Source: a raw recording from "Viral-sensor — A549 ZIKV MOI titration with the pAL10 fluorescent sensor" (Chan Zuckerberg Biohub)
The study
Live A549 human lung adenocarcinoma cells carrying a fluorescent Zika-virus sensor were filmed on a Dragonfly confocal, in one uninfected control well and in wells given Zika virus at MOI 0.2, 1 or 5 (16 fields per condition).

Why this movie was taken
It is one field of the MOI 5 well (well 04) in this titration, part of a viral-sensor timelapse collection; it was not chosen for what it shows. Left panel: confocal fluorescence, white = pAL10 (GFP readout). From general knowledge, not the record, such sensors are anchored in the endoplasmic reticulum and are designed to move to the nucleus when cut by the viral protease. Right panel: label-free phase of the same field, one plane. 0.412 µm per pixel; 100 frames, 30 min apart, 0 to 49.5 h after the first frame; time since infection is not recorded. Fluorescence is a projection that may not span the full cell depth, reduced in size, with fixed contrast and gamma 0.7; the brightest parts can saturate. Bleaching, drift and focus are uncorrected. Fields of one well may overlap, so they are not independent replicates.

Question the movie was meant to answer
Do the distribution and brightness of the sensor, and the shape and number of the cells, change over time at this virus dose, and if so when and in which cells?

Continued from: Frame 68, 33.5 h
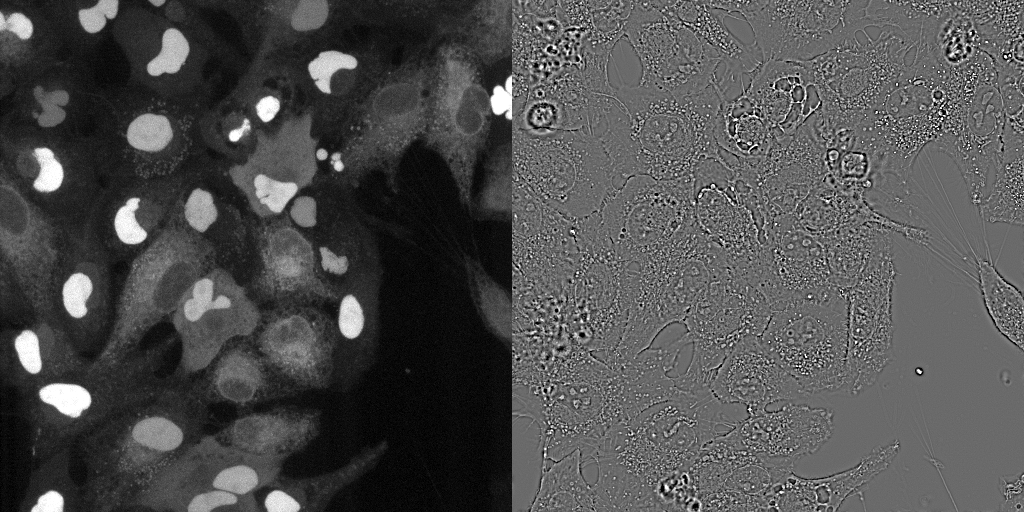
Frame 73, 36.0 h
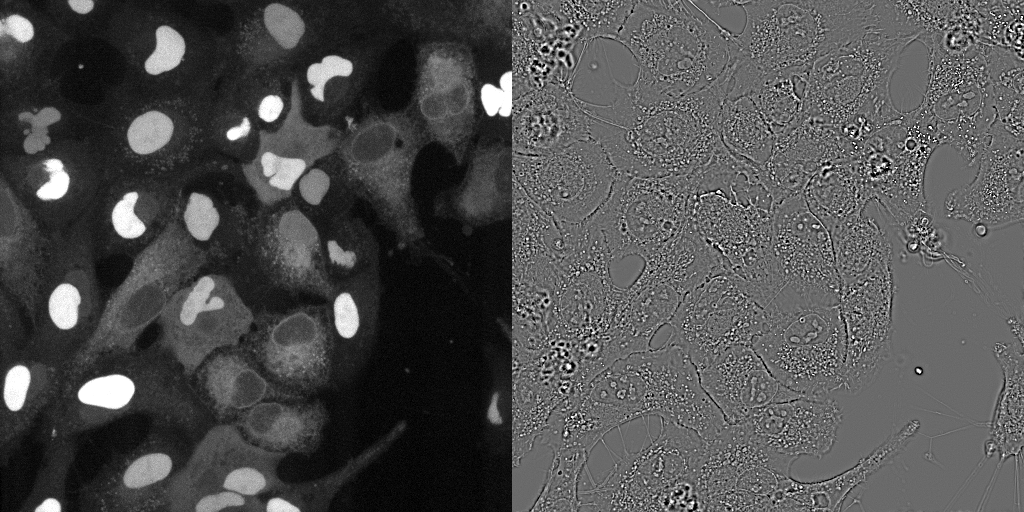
Damage in the converted cells is partly reversible. In the two upper-centre daughters, vacuoles remain large through 35.0 h, then shrink by 35.5-36.0 h while GFP stays in compact nuclei. My paraptosis suggestion is therefore weakened for them; the swelling may have been fluid-filled endocytic compartments rather than ER, though their identity is unknown.

Nuclear shape is also dynamic. The notched left-hand nucleus becomes nearly oval by 35.0-36.0 h although the rounded mass stays beside it, so a growing mass does not by itself explain the notch; nuclear rotation could contribute. Farther up the left side, a crescent nucleus becomes more irregular.

The upper ER-patterned cell in the central column probably begins releasing pAL10, as its nucleus fills evenly and loses its rim by 36.0 h. The two lower daughters both keep rimmed, dim nuclei, still tethered after mitosis.

At the gap, the link to the retreating motile cell breaks up into blebs from 34.0 h, while the adjacent unconverted cell extends into the opening.

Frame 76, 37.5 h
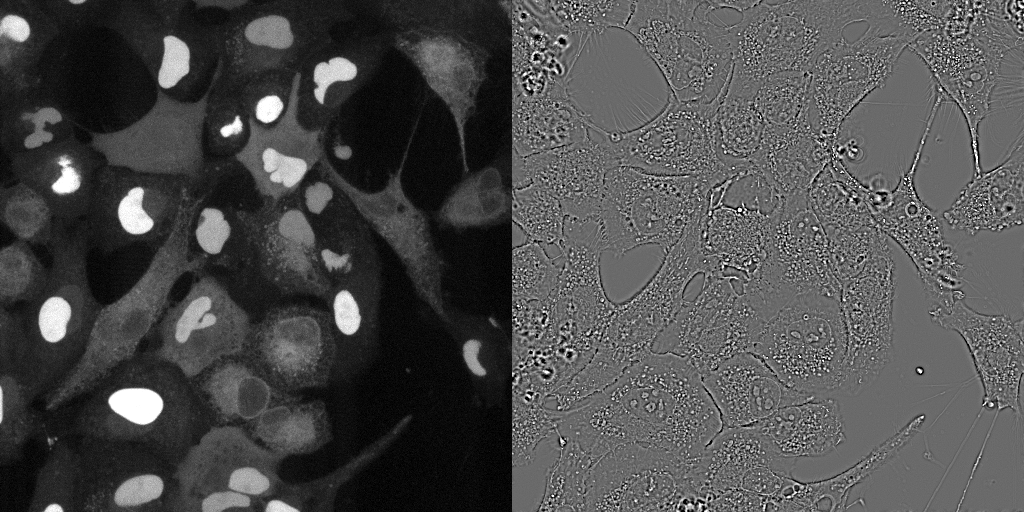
Tension is pulling the thinned sheet apart, while cells with and without sensor release stay active. At upper right, ER-patterned neighbours lengthen and separate, joined by thin tethers at 37.5 h. The hole left of the long unconverted cell widens as that cell narrows. On the far side of the gap, a converted cell with a curved nucleus advances on trailing fibres to the sheet's edge, so release does not stop migration.

At upper left, the oval converted nucleus is intact through 37.0 h, but by 37.5 h GFP fills the whole cell evenly as its upper edge retracts. Mitotic entry or nuclear-envelope rupture both fit; re-import into one nucleus or two would separate them.

A left-edge unconverted cell rounds around a dark centre at 37.0 h and is two small, apparent daughters by 37.5 h, too early to judge cleavage. In the lower central group, the uppermost cell's nucleus rises to match its ER, perhaps early cleavage, while the two cells below keep dim nuclei.

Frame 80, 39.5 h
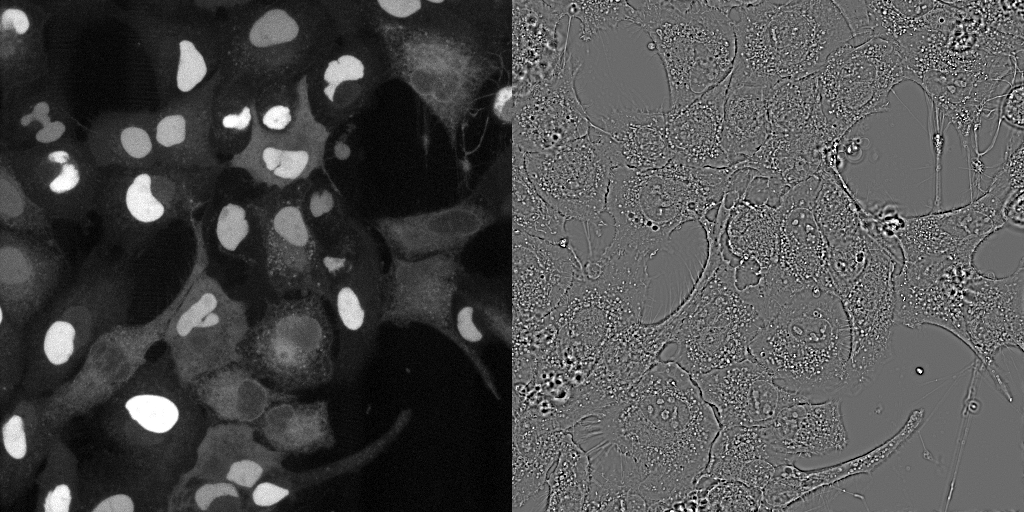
The converted upper-left cell was dividing, which rules out my nuclear-envelope rupture alternative. It is a smooth ovoid at 38.0 h and two rounded daughters at 38.5 h, and both daughters have clearly GFP-filled nuclei by 39.0-39.5 h. Soluble sensor is thus re-imported within about an hour of division.

The two left-edge daughters flatten, and their nuclei shift from darker than the cytoplasm to brighter by about 38.5-39.5 h. Protease is probably now cutting pAL10, since earlier unconverted daughters rebuilt their envelopes with dim nuclei. In the lower central group, the uppermost nucleus now slightly exceeds much of its ER, strengthening the case for early cleavage, while the two cells below stay dim.

The sheet partly reconnects on the right: the long unconverted cell lets go of its upper attachment, shortens and spreads against its neighbours, while its former tether to the upper-right cell breaks into beaded fibres. Left of centre, the elongated unconverted cell thins its upper process as its body shifts away, its nucleus still dim.

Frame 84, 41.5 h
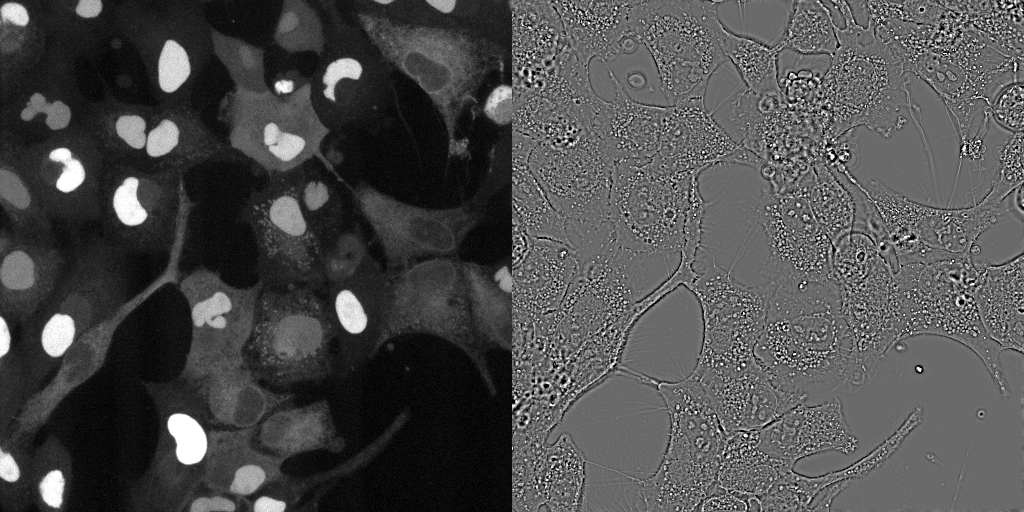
Cell death and retraction are now opening the converted part of the sheet. The two upper-centre daughters probably undergo apoptosis: the left nucleus condenses by 40.5 h and its GFP is gone at 41.0 h, while the right shrinks to a compact remnant by 41.5 h as bubbling bodies gather in phase. Vacuole shrinkage at 36 h was therefore not lasting recovery. Just below, a converted oval nucleus keeps its GFP through 41.0 h, but by 41.5 h both signal and cell give way to bare substrate; abrupt retraction with death or detachment fits.

Near the lower left, the cell with the brightest nucleus withdraws rightward, and its nucleus becomes kidney-shaped. The neighbouring unconverted cell is left as a thin, stretched strap, its nucleus still dim.

Sensor release still does not prevent division: the top-centre converted cell loses its nuclear GFP pattern by 40.0 h and appears as two daughters by 41.5 h. In the lower central group, the uppermost nucleus fills more evenly, supporting cleavage, while the two below stay dim.

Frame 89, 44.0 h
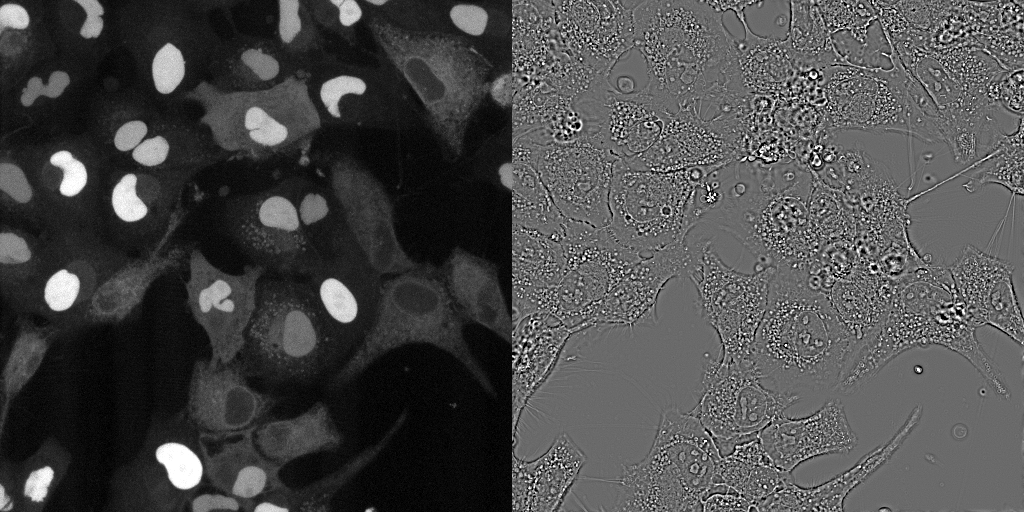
The stretched, unconverted strap cell was not failing: it divides and reuses its old attachments to respread. It stays long through 42.0 h, then by 42.5 h collapses into a rounded body with clumped pAL10, held by thin fibres. Two bodies are visible at 43.0 h, and they elongate in opposite directions, one toward the gap and one down the former process, so retraction fibres probably guide respreading. At 44.0 h the gap-side daughter again has a dim, rimmed nucleus; its sensor is still tethered, without detectable cleavage.

The top-centre daughters behave oppositely, as both regain GFP-filled nuclei by about 42.5 h, consistent with re-import of already released sensor.

Right of centre, a converted cell dies. Its small, irregular nucleus held GFP at 41.0 h; at 41.5 h the cell was round with GFP spread dimly through it, and by 42.0 h it is a bubbling cluster that never respreads, fitting apoptosis after envelope failure. The nearby unconverted cell then lengthens upward, perhaps into the space freed. In the lower central group, the uppermost nucleus now clearly exceeds its surrounding ER, so cleavage there looks firm, while the two below remain dim. The multilobed-nucleus cell withdraws from its lower neighbour, leaving only a narrow contact.

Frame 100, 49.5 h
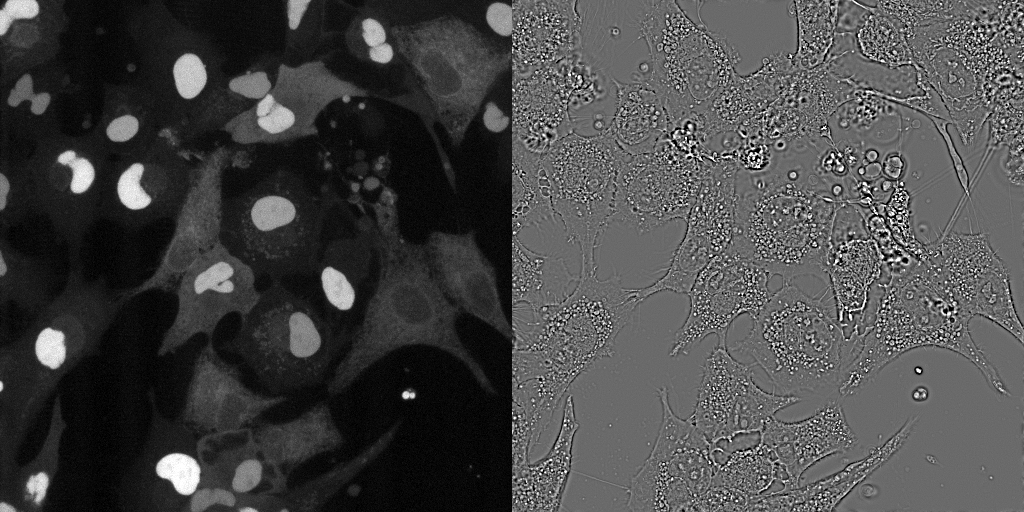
Cell death now outpaces repair at the centre and right, again with or without visible sensor release. The elongated unconverted cell right of centre keeps its ER pattern through 46.0 h, has collapsed into blebs by 46.5 h and leaves bubbling fragments, fitting apoptosis before detectable cleavage. Among converted cells, the crescent nucleus at upper right distorts at 44.5 h and is gone at 45.0 h as its cell withdraws; the rounded body with clumped GFP seen there from 46.0 h is probably its apoptotic remnant. One of two touching upper-left nuclei stays smooth through 47.0 h, condenses into bright lumps at 47.5 h and is fragments by 48.0 h. Its neighbour's nucleus stays oval, so death is not synchronised.

Survivors fill the space: the strap cell's gap-side daughter spreads, then stretches upward toward the debris, its nucleus still rimmed and not enriched in GFP.

By the end, roughly four in five nuclei are GFP-rich, yet a few cells remain tethered. Release has usually preceded death by many hours, but is neither sufficient for prompt death nor required for it. Uninfected cells in the same experiment still spread with dim nuclei at this time, so infection probably drives both changes.

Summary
A549 cells hold pAL10 on the ER. In infected cells the Zika NS2B-NS3 protease probably cuts it, and the freed GFP enters the nucleus. At 0 h most cells showed lacy ER, rimmed nuclei and dim nuclear interiors. The sheet grew and divided, and from about 9 h individual cells filled their nuclei over roughly 2-4 h. By 19 h about three in four nuclei were GFP-rich, and many became kidney-shaped or lobed, some within an hour or two of re-forming after mitosis, perhaps around perinuclear replication compartments. Release continued to at least 44 h, while some cells never showed it.

Mitosis continued in both states. Unconverted daughters usually rebuilt dim, rimmed nuclei, whereas converted daughters re-imported GFP within about an hour, so mixing at mitosis does not explain the shift. Death began at the field margins at 19.5-20.5 h, reached the interior at 24-26 h and recurred to the end. It struck converted and unconverted cells alike, while retraction opened holes and survivors respread. Many converted cells remained attached at 49.5 h, so release is not a prompt death signal.

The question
Largely answered for this field. Sensor distribution clearly changes, from ER to nucleus, cell by cell: compare 0 h with 19, 30 and 49.5 h. The first convincing shifts come at 9-11 h. Three uninfected fields kept ER-patterned cells with dim nuclei to 49.5 h, and a second MOI 5 field converted over a similar period, so infection is the likely cause. Those controls come from one well, and protease cutting itself was not tested. Median cell signal fell about 60%, against 30-40% in two uninfected fields, so bleaching alone probably does not explain cytoplasmic dimming; saturation and projection still prevent a measure of total sensor. The bright pair was ambiguous from the start.

Shape changes too: nuclei deform from about 13-16 h, and cells vacuolate, retract or bleb, mainly after 24 h. Growth and migration first fill the gap, then death and retraction reopen the sheet by 37.5-49.5 h, while uninfected fields kept filling. Cells enter and leave the field, so net number is unresolved. Dose dependence was not examined.

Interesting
1. Some lineages stay tethered through division and to 49.5 h beside converted neighbours. They could be uninfected, resistant, or infected below detection. The pattern is well supported, its cause unknown. Stain for NS3 and double-stranded RNA at the end and match to tracked lineages, including a non-cleavable sensor as control.

2. Nuclear folding often follows mitosis of converted cells, is partly reversible and sometimes occurs without visible release. It may reflect replication compartments, cytoskeletal force or both. Reversibility is fairly sure, mechanism weak. Image an ER or viral marker with a lamina marker, then perturb microtubules or actomyosin. The same imaging could test the brief GFP floods at 24.0 and 33.0 h, probably envelope ruptures.

3. Death is poorly coupled to release: one cell collapsed by 46.5 h still ER-patterned, while many converted cells survived for hours. Bystander signalling or undetected infection could explain the former. In other work, RIG-I signalling protected A549 cells from Zika-induced apoptosis at low dose (PMC7349056), so uneven innate responses might set who dies. I am moderately sure of the uncoupling, since only one field was followed. Add a caspase reporter, and block interferon or death-receptor signalling in infected and uninfected wells.

